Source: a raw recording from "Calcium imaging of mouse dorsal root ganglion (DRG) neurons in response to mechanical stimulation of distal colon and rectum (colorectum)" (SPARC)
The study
The authors record sensory neurons in ex vivo DRGs (T12 to S1) still connected to the colorectum, in warm Krebs solution, while applying distension, mucosal shear or chemicals to the gut, to characterise colorectal afferents and map their locations among ganglia.

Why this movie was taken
It is one of many recordings made to survey responses across ganglia, mice and stimuli; nobody chose it for its content. It shows an L5 DRG of mouse 20200907 (saline group; sex not given). VGLUT2 sensory neurons express GCaMP6f, brighter when calcium rises. The stimulus, read from the file name, is graded colorectal distension (15 to 60 mmHg); onset times are not recorded. Widefield. Left: fluorescence as deposited, reduced in size. Right: the same field aligned, showing each spot's rise over baseline relative to its surroundings (black none, white 5%), lightly smoothed in space and time. The right panel hides field-wide changes; movement, focus shifts, debris or dust can light it up. One frame in 7 of 1225 was kept (175), so brief events can be missed. No time stamps; complete recordings of the series last about 30 to 35 s. Scale unknown. Only a small share of a ganglion's neurons serve the colon.

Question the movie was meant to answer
Do any neurons in this ganglion change their calcium signal during colorectal distension, and if so, which and when?

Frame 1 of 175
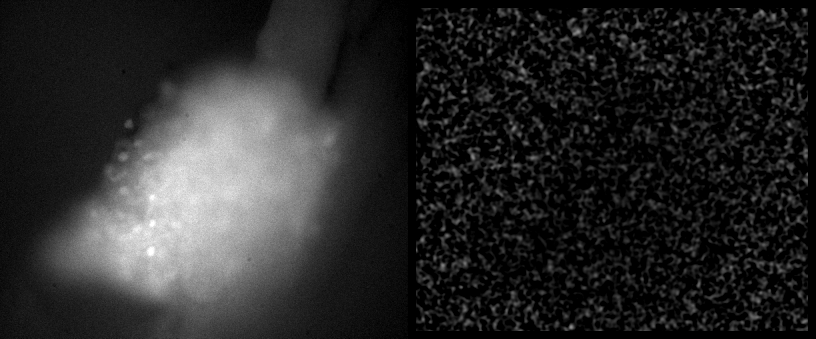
The ganglion holds the cell bodies of sensory neurons whose peripheral axons, for a small share of them, run to the colorectum, while their central branches enter the spinal cord through the dorsal root. When the gut wall stretches, mechanically gated channels in colonic endings depolarise them and spikes travel toward the cord. A spike that also invades the soma opens voltage-gated calcium channels there, and GCaMP6f in the VGLUT2 neurons brightens within a fraction of a second, then dims over a second or two as calcium is cleared. In an earlier study with this kind of preparation, one spike usually raised the somatic signal by more than 3%, and pressure was applied in four 5-second steps (15, 30, 45 and 60 mmHg). Only 7 of its 791 colorectal afferents lay in L5, and all seven were high-threshold (PMC6513768). So few responders are expected here, probably favouring the higher steps.

At the start the ganglion appears to be at rest. Round somata stand out along one flank and near one tapered end, where a few are much brighter than their neighbours; this could reflect more GCaMP, raised resting calcium, a shallower position or a damaged cell, so it is not evidence of firing. The two brightest are clipped in the fluorescence view, so only the rise-over-baseline map could show a further rise in them. Deeper neurons merge into a diffuse glow, and a dimmer trunk, probably nerve or root, leaves the opposite end. That map shows only fine noise, inside and outside the ganglion alike, with no soma-sized response yet.

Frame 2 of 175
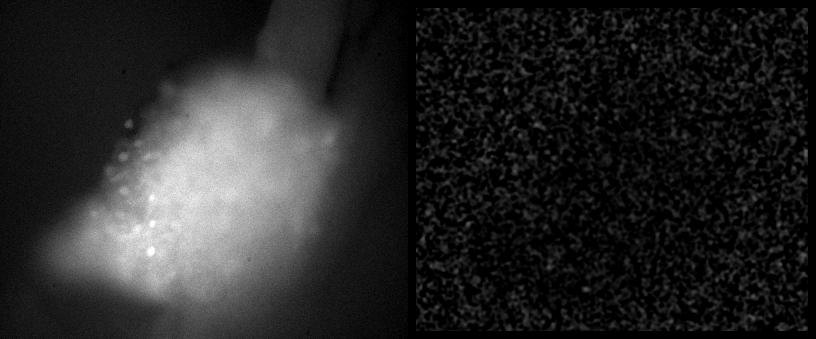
The ganglion's neurons stay at rest: no soma brightens over this interval, roughly a fifth of a second if the recording lasted the usual 30 to 35 s. The handful of bright somata near the tapered end and the dimmer ones along the flank keep the same relative brightness. That steadiness fits a fixed property such as GCaMP content or depth, or a stably raised resting calcium, better than a transient caught midway, though so short an interval cannot separate these.

The rise-over-baseline map still holds only grain that reshuffles between frames, with no patch persisting at a cell body. The grain is fainter overall, inside and outside the ganglion alike, so this is a change in noise, probably from the temporal smoothing having fewer frames to average at the very start, and not neurons quieting. Either distension has not begun, or pressure has not yet recruited a visible colonic afferent here.

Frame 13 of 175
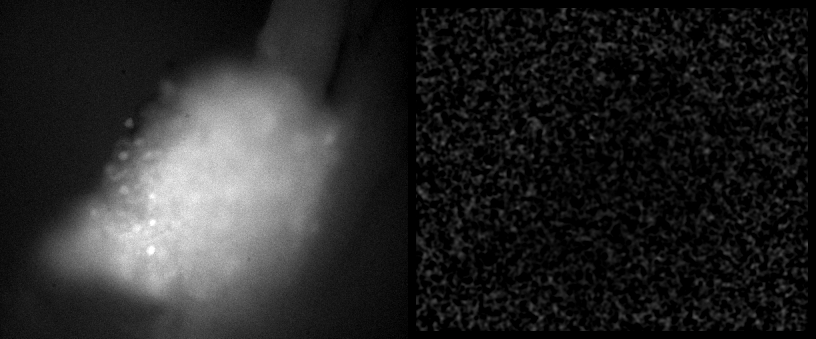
The colon is probably being stretched for the first time, and the neurons resolved here do not visibly answer. Around frames 8 and 9, about 1.5 s in if the recording has the usual length, the whole ganglion jumps by about a tenth of a soma's width, away from its lower edge, and stays there. Other recordings of this ganglion at different depths, and one of the L1 ganglion from the same mouse, jump within a frame or so of the same point. The movement therefore follows the recording's schedule, as valve-driven pressure steps would (four 5-second steps in an earlier study, PMC6513768), and not chance bath flow. That it is a pull passed along the nerve from the distending gut is an inference, because no pressure trace exists.

No visible soma brightens and holds its rise. The bright somata near the tapered end keep their relative brightness, which strengthens the earlier reading of a standing property (indicator content, depth, or a stably raised resting calcium) and not the tail of a burst. The rise-over-baseline map holds only shifting grain. If this is the lowest step, silence fits the rarity of colonic neurons in L5, though a deep responder could be diluted by the glow of its neighbours.

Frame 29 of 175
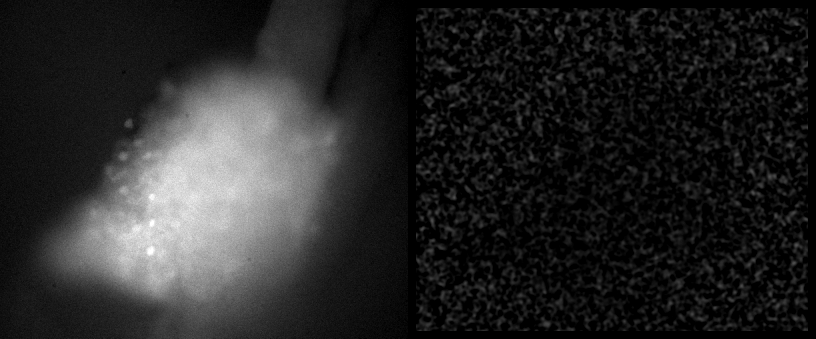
The ganglion's neurons stay quiet for roughly another 3 s (assuming the usual recording length) while the ganglion remains displaced, so the first stretch is probably still being held. The tissue creeps back slowly by about half of its earlier jump, as a viscoelastic nerve and gut wall might relax under a steady load. No visible soma brightens and holds its rise, the bright somata near the tapered end keep about the same relative brightness, and the rise-over-baseline map holds nothing that stands clear of the grain.

This quiet also suggests little strong spontaneous bursting among the resolved neurons. In a similar preparation a single spike usually lifted somatic GCaMP6f by more than 3% and took 1 to 2 s to fade (PMC6513768), so in a sharply resolved soma even one spike should often show. In a cell diluted by out-of-focus glow it could still be lost. Probably no resolved neuron is recruited by this step, which is expected if L5 holds mostly high-threshold colonic afferents.

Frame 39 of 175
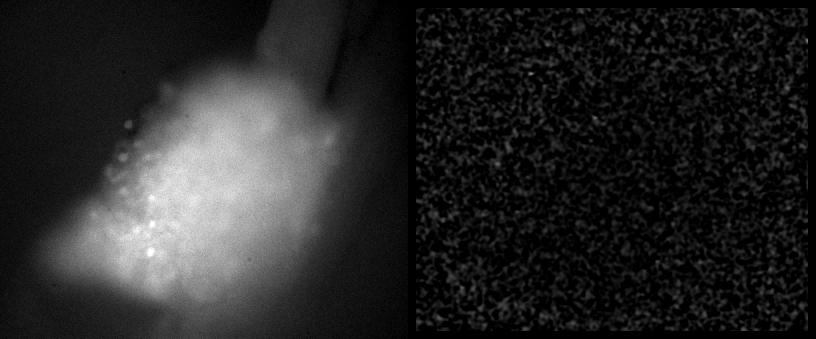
The first stretch is probably being released, and no neuron shows a convincing calcium response as it ends. From about frame 32 the whole ganglion shifts back toward its lower edge by about a tenth of a soma's width, with the bright somata keeping their relative brightness, as expected of tissue displacement and not of calcium entry. Recordings of this ganglion at other depths, and of the L1 ganglion of the same mouse, shift at nearly the same frame, so the movement is tied to the stimulus schedule and not to chance bath flow or drift. The displaced period lasted about 24 kept frames, 4 to 5 s if the recording has the usual length, close to the 5-second steps used in an earlier study (PMC6513768).

Two pinpoint signals grow late in the interval on the rise-over-baseline map. They sit at dark specks that stay fixed while the tissue shifts, one of them outside the ganglion, so they are almost certainly dust exposed by the motion alignment and not firing cells. No signal of that kind settles on a soma, so neither the hold nor the release visibly excited a neuron resolved here.

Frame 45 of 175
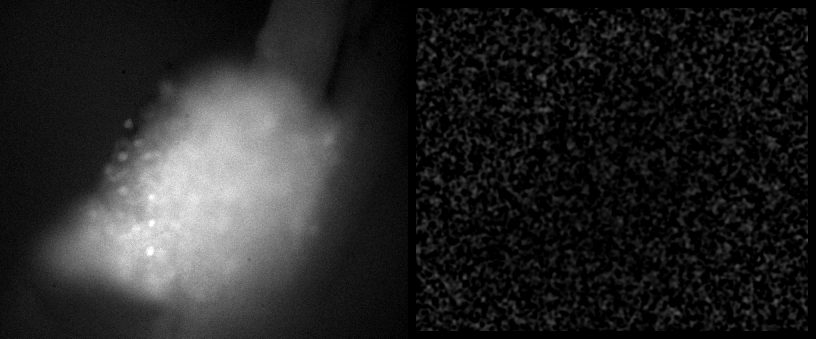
A second pressure step probably begins here, again without a visible calcium response. Around frames 41 and 42 the ganglion jumps away from its lower edge a second time, with some sideways slip, and stays displaced to the end of the interval (about 1 s in all, assuming the usual length). The bright somata near the tapered end move together with unchanged relative brightness. The jump comes about 33 kept frames after the first, and recordings of this ganglion at other depths jump at the same point, so it looks like the next step of a schedule. A passing contraction or a disturbance of the bath would not repeat so exactly.

The two pinpoint signals at the fixed specks fade within the first few kept frames, which supports reading them as dust exposed by movement. The remaining rise-over-baseline signal is grain that settles on no soma. Many stretch afferents fire best as pressure rises, so this was a good moment to catch one, and no resolved neuron responded.

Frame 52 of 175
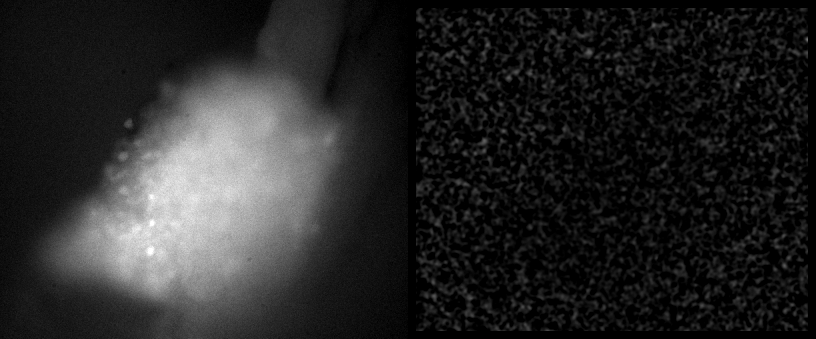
The ganglion's neurons remain quiet for about another second (assuming the usual recording length) while the ganglion stays displaced, so the second stretch is probably being held. Apart from a slow creep, the bright somata near the tapered end and the rounder ones along the flank hold both position and relative brightness. The rise-over-baseline map shows only grain that rearranges from one kept frame to the next, with no patch staying on a cell body.

Because GCaMP6f signals from a burst last many hundreds of milliseconds, a delayed response to the pressure rise in a resolved soma should have outlasted several kept frames, and none appears. Roughly 10 s in, the pressure has probably reached its second level without recruiting a neuron resolved here. Either that level is below the threshold of any colonic afferent in view, or few such afferents lie in view; the silence cannot decide between these.

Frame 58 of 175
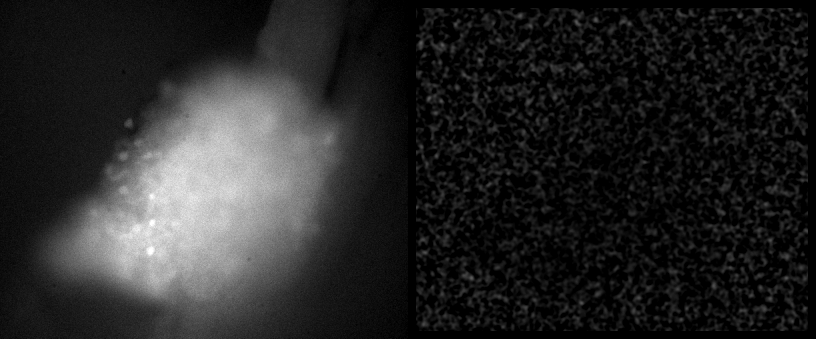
The ganglion's neurons stay at rest for about another second (assuming the usual recording length). The bright somata near the tapered end and the rounder ones along the flank keep their relative brightness, and the tissue holds essentially the same displaced position, as if the second stretch were still on. The rise-over-baseline map still carries only grain that rearranges from one kept frame to the next, and none of it stays on a cell body long enough to resemble a GCaMP6f transient.

About a third of the way through the recording, no resolved neuron has shown a clear response. The pressure is probably still below threshold for any colonic afferent in view, or the responsive cells are too deep or too few to detect. Sustained firing by a slowly adapting afferent would be expected to show during such a hold, so this quiet argues against one among the resolved somata.

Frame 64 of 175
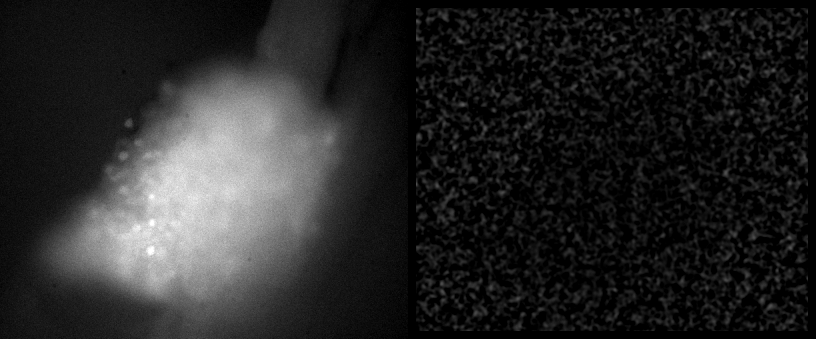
The ganglion's neurons show no calcium response over roughly another second (assuming the usual recording length), and the tissue stays put late in what is probably the second pressure step. The bright somata near the tapered end and the rounder ones along the flank keep their positions and relative brightness. The grain in the rise-over-baseline map rearranges between kept frames without settling on a cell body.

Colonic stretch afferents in other preparations often fire most strongly as pressure rises and then adapt, so late in a hold only a slowly adapting or strongly driven neuron would still be firing. No such neuron is resolved here, though weak firing or a deep responder would still go unseen.

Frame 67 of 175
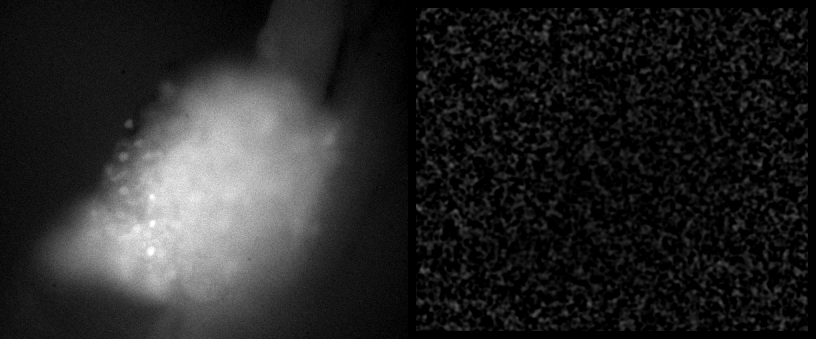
The second stretch is probably being released, and the ganglion's neurons stay at rest through it. Over about half a second (assuming the usual recording length) the whole ganglion begins to shift back toward its lower edge, by about a twentieth of a soma's width, as it did when the first displaced period ended. Recordings of this ganglion at other depths start the same return within a frame or so. The bright somata near the tapered end and the rounder ones along the flank keep their relative brightness. The rise-over-baseline map holds no patch that stands clear of the grain and stays on a cell body.

Half a second is long enough to catch the rise of a GCaMP6f signal from a strong burst, so no resolved neuron appears to have begun one as the gut was unloaded.

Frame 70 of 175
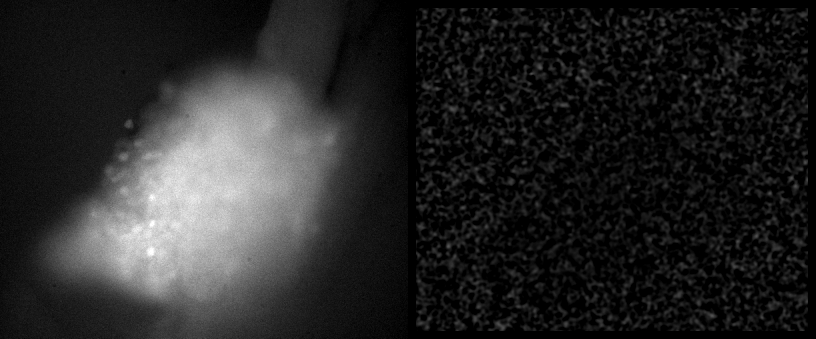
The ganglion's neurons did not visibly change over another half second or so (assuming the usual recording length), probably in the pause between two pressure steps. The tissue has returned toward its starting position and creeps only slightly. The bright somata near the tapered end and the rounder ones along the flank keep their relative brightness, and the grain in the rise-over-baseline map rearranges without building up on any cell body.

Together with the previous interval, this gives about a second in which a GCaMP6f rise that began unnoticed earlier should have grown toward its peak, so a slowly developing response in a resolved soma is also unlikely here. At about 40% of the recording, no colonic afferent has been identified in this ganglion. Pressures still below threshold, or responders hidden in the deep glow, remain possible.

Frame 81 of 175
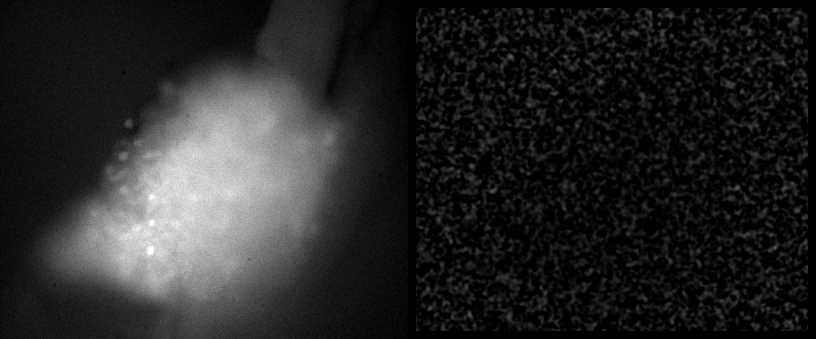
A third pressure step probably begins here, and no resolved neuron visibly answers its onset. Around frames 73 and 74 the ganglion jumps away from its lower edge once more, by a little under a tenth of a soma's width, and stays displaced. The jump comes 32 to 33 kept frames after the second, and recordings of this ganglion at other depths jump at the same point. The bright somata near the tapered end and the rounder ones along the flank keep their relative brightness through it. On the rise-over-baseline map the faint brighter flecks come and go, both over the ganglion and over the empty bath beside it, so they are noise and not calcium entering somata.

This window of about 2 s (assuming the usual recording length) is long enough for a strong burst to have raised GCaMP6f and begun to fade, and no resolved soma did either. If the steps rise as planned, this would be a pressure (45 mmHg in an earlier study, PMC6513768) well into the noxious range, so the silence points to few high-threshold colonic afferents among the resolved somata. A weak or deep responder would still escape notice.

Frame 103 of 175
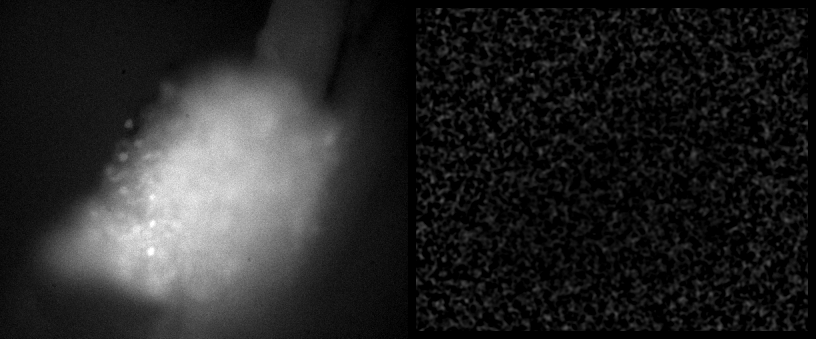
A soma-sized spot near the tapered end takes up the first clear signal of the recording. On the rise-over-baseline map a patch about as wide as a flank soma appears at frame 99, peaks at frame 100 and sinks into the grain by frame 103 or 104, a course of about 0.8 s (assuming the usual recording length). It lies among the dimmer somata between the brightest ones and the tip, and corresponds to a rise of roughly 2 to 3% of the local brightness. Two much fainter bumps at the same site, near frames 86 and 93, are not clear of the grain on their own. A spike or two invading one neuron's soma would look like this.

The timing does not fit a simple stretch response. The ganglion stays displaced until about frame 97, then shifts back toward its lower edge within a frame or two, in step with recordings at other depths, so the third stretch had probably just been released when the patch peaked. Firing on release, ongoing firing unrelated to the gut, or a focus change during the shift could each explain it. The earlier releases, with similar shifts, lit no such patch, which argues against a plain movement effect. Elsewhere the bright somata keep their relative brightness and no prolonged firing appears.

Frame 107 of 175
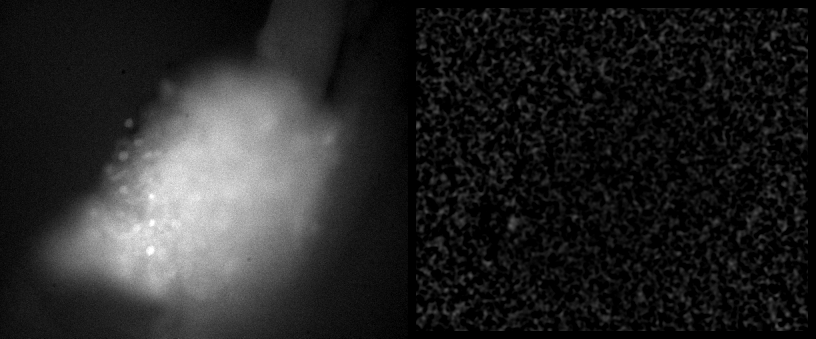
The same soma-sized spot near the tapered end rises again, which makes it the best candidate neuron in the recording. In the last two kept frames a patch of the same size and strength returns at the site that lit around frame 100, after sinking into the grain in between. Return to one site within a small fraction of a soma's width is hard to get from random noise. It fits a neuron whose soma is invaded by a spike or two at a time, with voltage-gated channels admitting calcium and GCaMP6f brightening within a few tenths of a second.

This rise coincides with another jump of the ganglion away from its lower edge at about frames 106 and 107, shared with recordings of this ganglion at other depths, so a fourth pressure step has probably begun. A high-threshold afferent firing at step onset would look like this. But the neuron had brightened about 1.3 s earlier, between steps, so the match may be chance. A focus change during the jump could add to the signal, although the earlier jumps lit no such patch. The small rise could mean weak firing, or a cell diluted by out-of-focus glow.

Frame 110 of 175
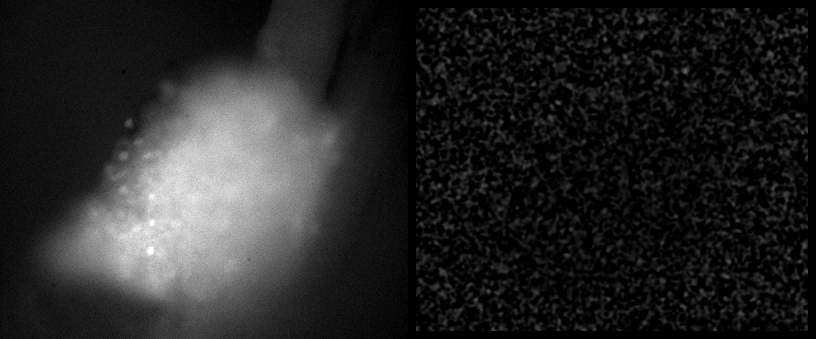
The candidate neuron near the tapered end dims as its calcium is cleared or its brief firing stops. Its patch is already weaker at frame 108 and is lost in grain by about frame 110, roughly half a second after its peak if the recording has the usual length. The ganglion stays in the displaced position it took at frame 106, so the fourth stretch is probably being held, and no other resolved neuron has begun to respond.

This fall is somewhat quicker than the 1 to 2 s usual for sensory somata in a similar preparation (PMC6513768). Brief pulses of similar length also recur in one strongly active soma of this ganglion recorded at another depth, so a short course on this baseline-subtracted map does not exclude a neuron. One or a few spikes remain the simplest reading. Continued vigorous firing to a held stretch would have kept the patch visible, so a sustained high-threshold response is not supported.

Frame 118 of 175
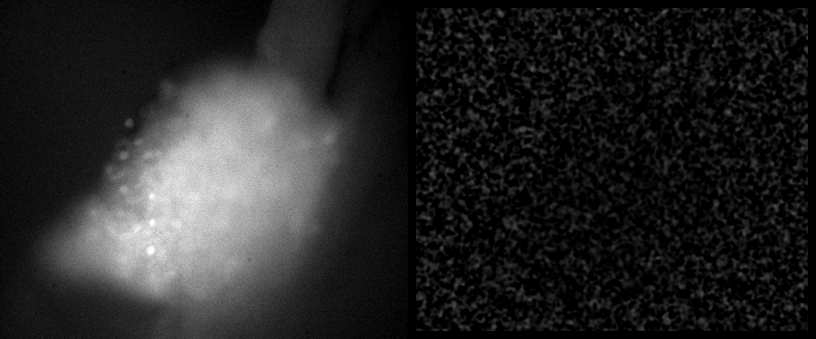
The candidate neuron near the tapered end probably brightens a third time, more weakly. At frames 117 and 118 a faint, roughly soma-sized patch returns to its site on the rise-over-baseline map, about 2 s after the last one if the recording has the usual length. Alone it would not stand clear of the grain, but it falls on the same spot as the two stronger rises. The bright somata keep their relative brightness, and the tissue moves only by a slow creep, so a jump of the ganglion does not explain this one.

The ganglion is still displaced, so the fourth and probably strongest stretch is likely being held. A neuron giving an isolated spike or two now and then would produce this pattern. It does not look like an afferent driven by steady pressure, which should keep lifting GCaMP6f, nor like a purely onset-tuned one. About two thirds of the way through, no other resolved neuron shows a rise.

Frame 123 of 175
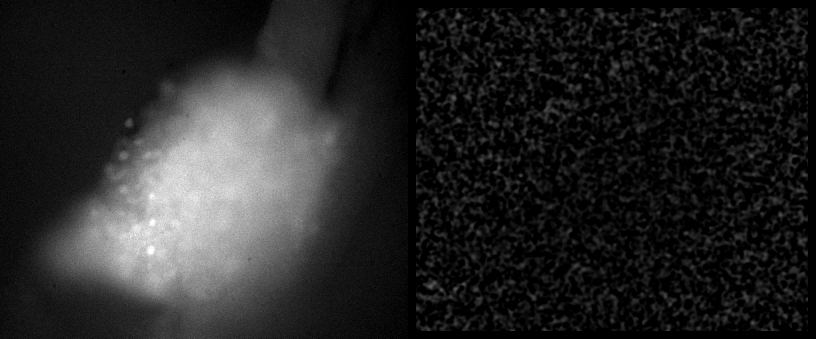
The ganglion's neurons show no new calcium response over about another second (assuming the usual recording length), while the tissue stays displaced as if the last stretch were still held. The faint third rise of the candidate neuron near the tapered end sinks back into the grain within the first few kept frames. The bright somata near the tapered end and the rounder ones along the flank keep their position and relative brightness.

On the rise-over-baseline map, a loose, faint cluster of grain lies along the ganglion's upper flank in the last two kept frames. It is no stronger than flecks over the empty bath, and temporal smoothing can carry noise from one kept frame to the next. It is therefore not evidence of calcium entering a soma, unless it tightens onto one cell and grows.

With about 70% of the recording gone, a strongly firing stretch afferent among the resolved neurons remains unseen. Most likely the colonic neurons in view are too few, too deep or too weakly active to detect.

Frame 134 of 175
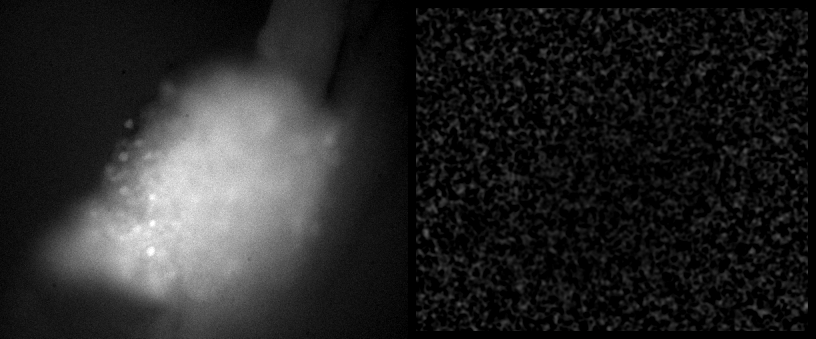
The last stretch probably ends here, and the candidate neuron near the tapered end brightens weakly once more. At about frames 130 and 131 the whole ganglion shifts back toward its lower edge by about a tenth of a soma's width within one kept frame, and stays there. Recordings of this ganglion at other depths, and of the L1 ganglion from this mouse, shift back within a frame of the same point. This closes a fourth displaced period, each about 24 kept frames long, which matches four graded pressure steps.

Over frames 130 to 132 a faint, diffuse patch returns to the candidate's site on the rise-over-baseline map, then fades. Because it peaks during the shift, movement or a focus change could have added to it, and alone it would not be convincing. The loose cluster along the upper flank dissolves instead of tightening onto a soma, so it was almost certainly noise.

The bright somata keep their relative brightness, and with just over three quarters of the recording gone, sustained strong firing in a resolved neuron has still not appeared. Sparse spikes in a deep colonic afferent could still go unseen.

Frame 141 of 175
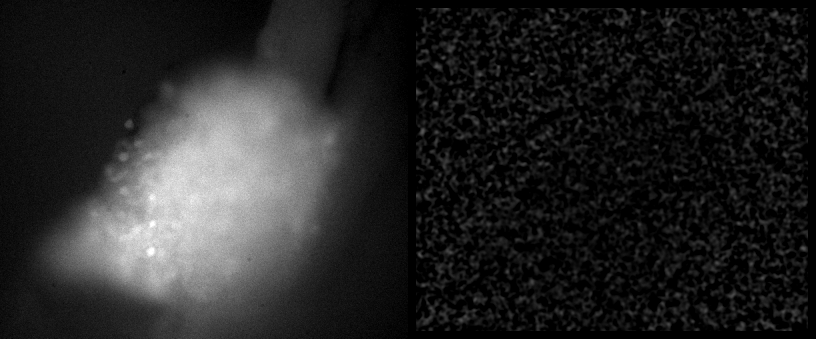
The candidate neuron near the tapered end probably brightens again after the last stretch has ended. Over frames 136 to 138 a faint, roughly soma-sized patch returns to its site on the rise-over-baseline map and sinks into the grain within about half a second (assuming the usual recording length). It falls on the same spot as the earlier rises, within a fraction of a soma's width, so it is most likely the same cell.

The ganglion is back in its undisplaced position and holds still apart from a slight creep, so no jump accounts for this rise. Repeated weak transients with the gut apparently loaded and unloaded alike fit a neuron with sparse ongoing firing better than one tuned to pressure. Each later patch is weak on its own, and the cell could be out of focus, so the number of spikes cannot be read. No other resolved soma rises, and the flank somata keep their sharpness and relative brightness.

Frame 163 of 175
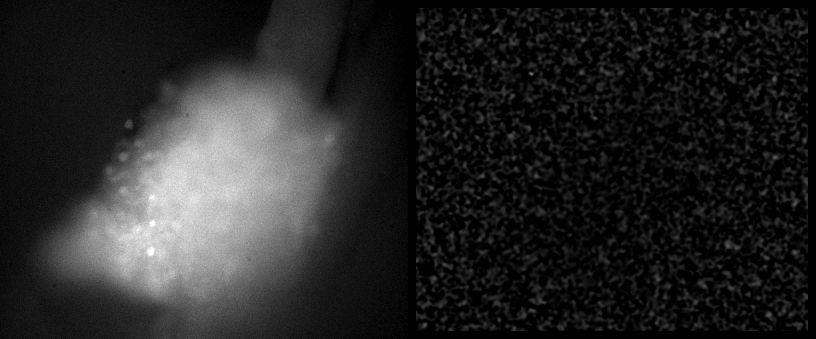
The ganglion's neurons show no sustained calcium rise over roughly 4 s (assuming the usual recording length), and the candidate neuron near the tapered end does not visibly brighten again. The tissue holds its undisplaced position with no further jump, so the stretch sequence has probably finished. The bright somata and the rounder ones along the flank keep their relative brightness.

The sharpest new point on the rise-over-baseline map lies outside the ganglion, at one of the fixed dark specks seen earlier, so it is almost certainly dust exposed by a small realignment. A faint patch at the ganglion's edge, on the side away from the resolved somata, stands barely above the grain in the last frame only and has no clear cell body beneath it.

With over 90% of the recording gone, no colonic stretch afferent can be named with confidence. Prolonged strong firing in a resolved soma is unlikely; sparse spikes or deep responders could still be missed.

